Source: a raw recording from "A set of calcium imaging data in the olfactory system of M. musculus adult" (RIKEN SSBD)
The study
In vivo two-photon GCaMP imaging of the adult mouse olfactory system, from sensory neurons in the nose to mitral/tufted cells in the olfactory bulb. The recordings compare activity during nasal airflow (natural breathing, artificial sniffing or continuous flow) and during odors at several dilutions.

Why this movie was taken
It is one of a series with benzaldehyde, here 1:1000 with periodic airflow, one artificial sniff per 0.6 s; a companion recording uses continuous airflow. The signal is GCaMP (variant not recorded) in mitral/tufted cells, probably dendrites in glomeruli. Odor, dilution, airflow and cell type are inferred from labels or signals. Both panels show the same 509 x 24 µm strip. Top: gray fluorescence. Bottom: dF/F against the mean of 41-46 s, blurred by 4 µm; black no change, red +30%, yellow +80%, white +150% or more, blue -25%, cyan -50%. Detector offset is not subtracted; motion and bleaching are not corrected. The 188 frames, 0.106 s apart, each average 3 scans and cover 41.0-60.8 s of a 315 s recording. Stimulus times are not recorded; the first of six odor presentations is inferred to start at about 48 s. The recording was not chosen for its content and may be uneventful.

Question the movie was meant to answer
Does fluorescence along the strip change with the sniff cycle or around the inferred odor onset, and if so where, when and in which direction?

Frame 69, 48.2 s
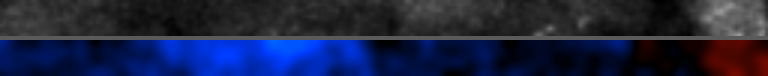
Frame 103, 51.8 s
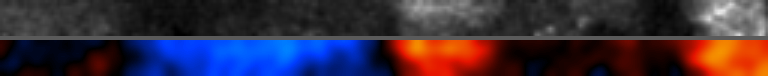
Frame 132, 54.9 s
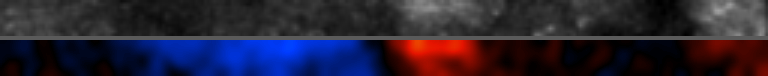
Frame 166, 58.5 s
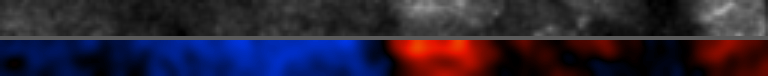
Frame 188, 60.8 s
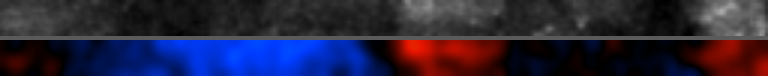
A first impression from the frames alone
One region keeps a long, irregular calcium plateau that is only weakly tied to the sniff. Seen: after passing +150% this region falls within about 2 s to a raised level and stays near +25% until the movie ends, about 12 s after the surge. Tissue on both sides is near or below its mean by then. Its fluctuations become irregular, with a fall to 4-9% near 59.4-59.9 s and a rebound to about +30%. A rebound does not fit simple GCaMP decay or smooth odor clearance. Inference: a high-affinity receptor could still be detecting residual benzaldehyde, or recurrent excitation among sister tufts could have become self-sustaining. Weak locking to the sniff during the plateau favors a process inside the glomerulus, or a saturated input, over ordinary airflow drive.

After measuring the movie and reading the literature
One glomerulus stays active long after neighbors stop
In two recordings of the same strip of mouse olfactory bulb, one small processing unit stayed clearly brighter for about ten seconds after a brief odor response, with pulsed or steady airflow, while the tissue beside it was back near or below its starting level; why it did so is untested.

What holds the plateau up was not tested: there are no axon-terminal recordings, no drugs, no odor trace and only one presentation per movie. What can be said is that it is real.

In the periodic-airflow movie one glomerulus-like region rises at 49.06 s, reaches the display ceiling, and last exceeds +50% at 51.6 s. It then sags from 31 to 20% over the remaining seconds, while the tissue on the left averages -6% and on the right +1.5%. All 3 of 21 column blocks above +10% lie in it. The plateau repeats in the one other movie, with continuous airflow, falling from 26 to 15% and ending near baseline; 3 of the 4 blocks above +10% are in the same region. So it occurs in 2 of 2 movies and does not require sniff pulses. It is not strictly unique: under continuous flow the left-edge region keeps a steady +6 to +9%.

The inputs are single-plane strips, three-scan averages, blurred by 4 µm. Averaging could blunt fast changes and the color ceiling hides the true peak, but neither creates a raised level; the gray panel shows the same rise against a neighbour. Drift is sub-pixel and reference spots do not brighten. The 20-s excerpt cannot show when the main plateau ends.

Sniff locking weakens from 68 to 18% of variance but is still above chance (p = 0.018), and the continuous control shows none (p = 0.15). A region without a plateau in the main movie loses locking as well, so this does not favor a process inside the glomerulus. The late dip and rebound are ordinary for fluctuations of this size (p = 0.295). Irregular whole-region events occur before odor in the same pixels; their count, 4 then 6 and 3 then 6, is too small to show a change, though residual variability does rise.

Slow indicator decay is unlikely, because the region can fall by more than 20% within a third of a second during the plateau, and a neighbour that hit the same ceiling recovered quickly. Saturated input does not fit a level far below the peak. Prolonged sensory input and prolonged local excitation both remain; I lean slightly to input, because of the gradual sag.

The nearest paper opened, PMC8059884, already describes glomerulus-specific slow returns after odor and tonic signals without breathing rhythm. Still more similar titles could not be opened, nor the probable source. What is left is a two-movie example with an airflow comparison.

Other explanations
1. Lingering odor or slow shut-off of the sensory neurons of one receptor type (about 45%). For: gradual sag in P; A holds +6-9% under continuous flow and R keeps enlarged sniff peaks to about 52.5 s in main, so some input may outlast the surge. Against: odor carried in air pulses should give strong sniff locking, and P's is weak; odor bound to mucosa, or slow transduction, need not. Untested: no terminals, no odor trace.

2. Recurrent or intrinsic tuft activity (about 30%). For: region-wide synchronous events before and after, and a larger residual SD during the plateau in both movies. Against: such events predate odor and synchronous sensory input would look the same; the level sags instead of switching off. Untested: no blocker or silencing.

3. Slow indicator or calcium-buffer decay after the large surge (about 15%). For: P is among the strongest responders, and its true peak is clipped by the display. Against: N reached the same ceiling and was below +50% by 50.0 s; A peaked at 144% and averaged 0.4% over 51.5-52.5 s; P can fall by 22-24% in 0.32 s during the plateau in both movies, so its indicator is not slow. Buffer load in P alone is not excluded.

4. Odor still being delivered (about 5-10%): no stimulus trace; most other regions end within 1-2 s.

5. Motion, focus, bleaching or processing artefact (under 5%): see artefact checks.

6. Saturated input: disfavoured; the plateau is about +25% in a region that reaches +150% or more.

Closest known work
Nearest opened: PMC8059884 (passages read), glutamate imaging on mitral/tufted dendrites in mouse glomeruli. Same: glomerulus-specific "prolonged increases that returned slowly to baseline after odorant offset"; tonic signals without respiratory modulation in many glomerulus-odor pairs; matching calcium dynamics. Differs: glutamate sensor, other presentations. Left as new: only the pulsed against continuous airflow comparison in the same glomerulus, and the match between plateau pixels and pre-odor irregular events.

PMC4254087 (passages read): rat mitral spikes. Same: brief odor can trigger long bursts attributed to a regenerative plateau. Differs: bursts >100 s, asynchronous between neighbours, usually respiration-entrained.

PMC6597857 (passages read): mitral responses outlasting sensory input. Differs: single inhalations.

PMC4219419 (passages read): slow-decay mitral responses in single cells.

PMC13116878 (passages read): glomerulus-specific ongoing calcium fluctuations; no after-odor plateau in the passages.

PMC3610170 (passages read): sniff-dependent glomerular mitral/tufted activity; no such plateau in the passages.

Not opened: Patterson 2013 "odor afterimage" (PMC3761593) and Carlson 2000 "long-lasting depolarizations" (PMC6772924) are outside the open collection; Matsumoto 2009 "odor-induced persistent discharge of mitral cells" was seen only in a reference list. By title these are very close, so they are leads.

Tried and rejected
Dip and rebound as a distinct event: rejected, p = 0.295. Constant plateau: rejected, P sags about 2%/s in both movies. Complete loss of sniff locking: rejected (p = 0.018). An AR(1) null for locking gave p about 0 in the continuous movie too, where no 1.668-Hz drive is applied, so I replaced it with cycle jitter (p = 0.15 there, 0.56 before odor; 0.018 in main). Locking loss unique to the plateau: rejected, A loses it too. More irregular cycle heights: not found, P's cycle CV is 0.33 before and 0.18 after; it is the phase of the maximum that scatters. A rise in event rate: counts too small (4 to 6, 3 to 6). Two exponential fits are descriptive only: the start is clipped, and one continuous-movie fit degenerated. One script failed on a reshape and was rerun.

